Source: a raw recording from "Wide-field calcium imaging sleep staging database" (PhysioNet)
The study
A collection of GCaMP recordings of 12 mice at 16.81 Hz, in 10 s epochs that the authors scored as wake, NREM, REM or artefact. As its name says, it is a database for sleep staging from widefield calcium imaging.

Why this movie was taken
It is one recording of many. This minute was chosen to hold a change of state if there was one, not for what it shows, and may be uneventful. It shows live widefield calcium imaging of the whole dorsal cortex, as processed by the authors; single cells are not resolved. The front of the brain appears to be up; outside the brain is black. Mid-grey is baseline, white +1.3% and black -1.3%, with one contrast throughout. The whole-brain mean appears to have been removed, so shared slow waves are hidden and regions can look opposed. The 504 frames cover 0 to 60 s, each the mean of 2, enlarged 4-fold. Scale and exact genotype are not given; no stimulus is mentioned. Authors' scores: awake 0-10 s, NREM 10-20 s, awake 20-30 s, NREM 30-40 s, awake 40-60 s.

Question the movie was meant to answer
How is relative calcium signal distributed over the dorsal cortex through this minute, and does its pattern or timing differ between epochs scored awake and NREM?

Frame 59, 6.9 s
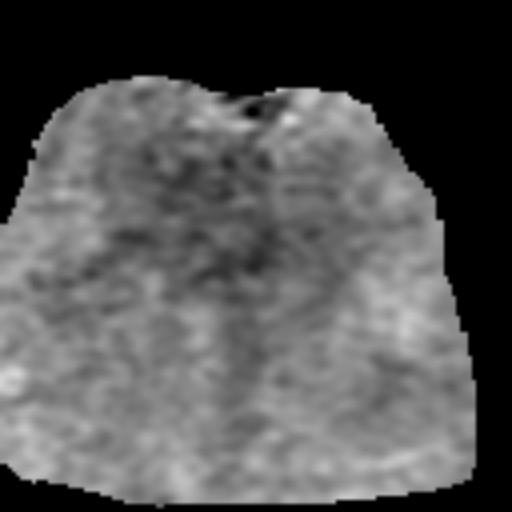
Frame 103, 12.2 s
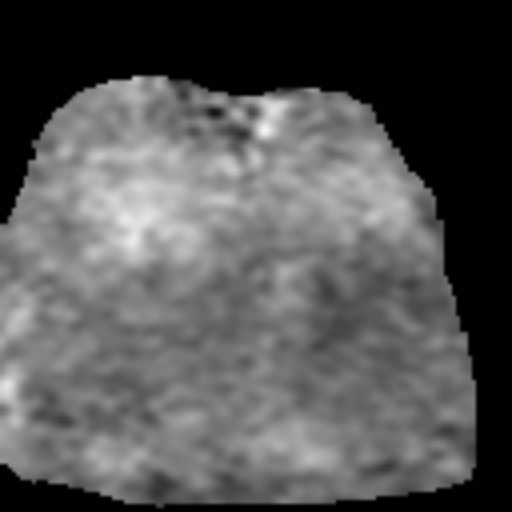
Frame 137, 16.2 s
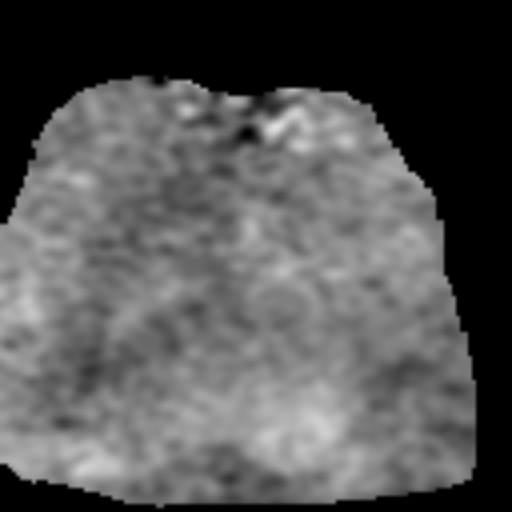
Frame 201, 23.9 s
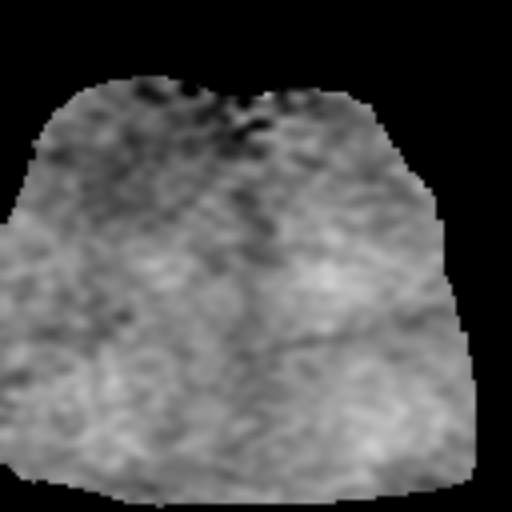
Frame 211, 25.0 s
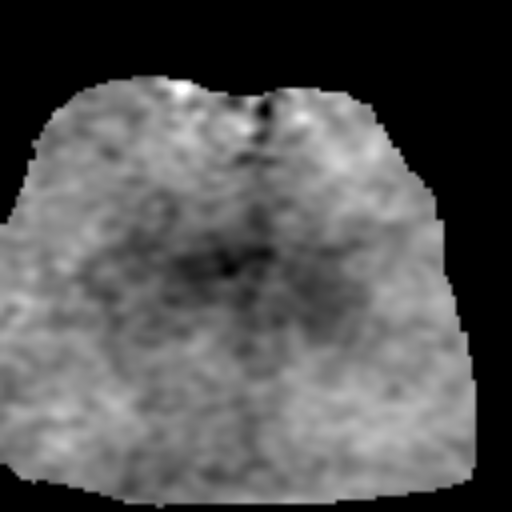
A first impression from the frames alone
A frontal motor lull biased to one hemisphere repeatedly precedes the two-sided sensorimotor trough. Seen in frames and notes: motor cortex dips mainly or first in the same hemisphere near 6.7, 17.1-17.5, 23.9-24.2, 29.0-29.3 and 52.2 s. Sensorimotor troughs follow on both sides near 8.0, 19.1, 25.0, 30.8 and 53.6 s, roughly 1-2 s later, and often deepen more on the other side. The earlier summary measured a lead of about 1 s for medial motor cortex but did not stress its bias to one hemisphere. The order occurs under both scores. Inference: a low-activity phase starting in motor cortex of one hemisphere may be relayed backward and then engage both sides through thalamus or callosum. Successive separate inputs, or chance order in a slowly cycling signal, could look the same. Some troughs lack this precursor (43.4 s has no clear one, 1.2 s starts with the movie, and the dip near 38.0 s is two-sided).

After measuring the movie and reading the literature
Motor dips lead; no consistent side predicts
In one sleepy mouse, mean-removed brain images show the front motor areas of both sides already low before 22 of 29 dips in the areas behind them (about 16 expected by chance), but which side was lower did not reliably foretell those dips.

The tests that would decide the mechanism cannot be run: the brain mean is already removed, blood correction and behaviour are not supplied, and nothing was silenced. What follows concerns order in the processed signal only.

The first reader saw motor cortex of one hemisphere fall before sensorimotor cortex of both. The pictures are real. At all five named times the image-left motor area is 25-30 grey levels below the right, and sensorimotor cortex of both sides is low 1.0-1.8 s later. At 52.2 s the difference is mostly a raised right side.

As a rule, the side bias fails. Automatic detection gives 29 sensorimotor troughs in four minutes of this mouse. Left motor was the lower one before 13 of them; nine precursors were clearly left-biased and nine clearly right-biased. In the main minute it is four of seven. The test finds added left dips of 0.8 SD but not 0.5 SD, so a small bias remains possible. Aligning to the fall instead of the minimum leaves a weak left trend in the main minute (p about 0.06), and one of twelve pooled variants reaches 0.044 uncorrected. This is a hint at most.

What survives is two-sided. Motor cortex was low before 22 of 29 troughs in Ms2 (p=0.009 by count), and before 8 of 13 in Ms7, where the mean but not the count is significant; Ms10 goes the other way with doubtful regions. The correlation lead in the main movie is about 1 s on both sides, pooled p about 0.001 over four movies, though two are not significant alone. It is missing from 20 to 40 s, and the same order holds for peaks. A window 0.5-2 s before the steepest fall shows nothing; the 0-1 s window does, so motor is low as the fall proceeds rather than long before.

The authors' mean removal could have made this lead. In simulation two areas exactly in phase but of unequal strength acquire a larger apparent lead than the data show, if posterior cortex is delayed. Pair-averaging could not; choosing a single minute could make a chance side preference look regular.

The nearest paper opened, PMC5648115, reports somatomotor calcium leading posterior cortex by about 0.1-0.2 s under anaesthesia. PMC6510533 shows ongoing activity is mostly bilateral, less so in secondary motor cortex during tasks. The record has no paper text and the authors' paper was not found. Left as new is only a slower apparent lead in two mice, to be tested in unsubtracted recordings.

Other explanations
1. Mean removal creates or stretches the lead. In simulation, motor and SM exactly in phase but of different gain, with posterior cortex delayed 0.5-1 s, give apparent motor-to-SM asymmetry +0.58 to +0.59 (real data 0.14-0.26); no delay gives 0.00, reversed delay -0.56 to -0.60. So this processing alone could have produced the motor-to-SM lead, though it needs some front-back delay somewhere. About 45% that it substantially shapes the result. Cannot be tested without unsubtracted data.

2. One-sided trigger relayed by callosum or thalamus (first reader). Against: 13/29 left-biased, 9 v 9, and zero-lag motor coupling r 0.72-0.81. For: weak fall-aligned trend in main. Silencing was not done. About 7%; a bias under about 0.5 SD, or only in this minute, is not excluded.

3. Unrecorded movement drives motor of one side, then sensory cortex. No behaviour supplied; facial movement is known to raise sensorimotor calcium (PMC9653484). About 25% contribution, untested.

4. Residual blood signal. Not testable; about 10-15% contribution.

5. Oblique view and non-homotopic mirrored ROIs. Shifts of 4 px and 4-16 s detrending keep the signs of the motor mean and of the difference in each movie, but no atlas alignment exists.

6. Excerpting: one minute was chosen for a state change, and pair-averaging gives 8.4 frames/s. Averaging cannot make a 1 s order; a 60 s excerpt with 7 troughs can easily show an accidental side preference.

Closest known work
Nearest: PMC5648115 (opened at search words; Thy1-GCaMP6 mice, global signal regressed for connectivity). Under ketamine/xylazine, somatomotor regions lead the whole-brain signal and visuoparietal regions lag, about 0.08 s each way, in the delta band; the order fades on waking. Same: frontal somatomotor calcium leads. Differs: tenfold shorter delay, anaesthesia, delays computed without global regression. Its Fig 7 caption describes such delay maps; figure not seen. Left as new: only an apparent lead near 1 s in mean-removed data from sleeping and waking mice, which mean removal may distort.

PMC6510533 (opened at search words): ongoing cortical calcium is mostly bilateral; M2 less so during task engagement. Same: one-sided motor fluctuation on a bilateral background. Differs: no precursor test.

PMC9653484 (opened at search words): sleep-wake cortical activity organised along the anterior-posterior axis with mainly symmetric components. Differs: no side-biased motor precursor in the passages read.

PMC5401891 (opened at search words, only references matched): abstract reports slow-wave motifs under barbiturate.

PMC7363462 (not opened, abstract opening only): cross-hemispheric spread of sleep slow waves after callosotomy, human EEG.

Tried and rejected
- Side bias, 12 pooled combinations of alignment, window and threshold: 1 at p=0.044 uncorrected (fall-aligned, 0-1 s, loose threshold), 1 at 0.060, the rest >0.10; in main the lowest are 0.061 and 0.065.
- Motor mean, same 12 pooled: 9 at p<0.05; not at minimum-aligned 1-2.5 s loose threshold (0.062), nor at fall-aligned 0.5-2 s (0.52, 0.53).
- Dip-triggered SM falls after left-biased dips: 6/9, 2/5, 3/7, 4/5; after right-biased: 3/9, 1/6, 4/4, 5/10; inconsistent. Low motor without bias had no consistent fall either (42, 61, 31, 36% of frames).
- The automatic detector takes the deeper 27.4, 32.0 and 54.6 s minima instead of the claimed 25.0, 30.8 and 53.6 s, hence the fall-aligned repeat.
- Left-right SM order: 0-0.12 s.
- Ms10: left-right difference leads SM in the lag test (p=0.009), but not before troughs (p=0.5); ROIs beside a strong lateral signal.
- Splices, drift and saturation not the cause.
- Not possible here: restoring the mean, blood correction check, behaviour, silencing.

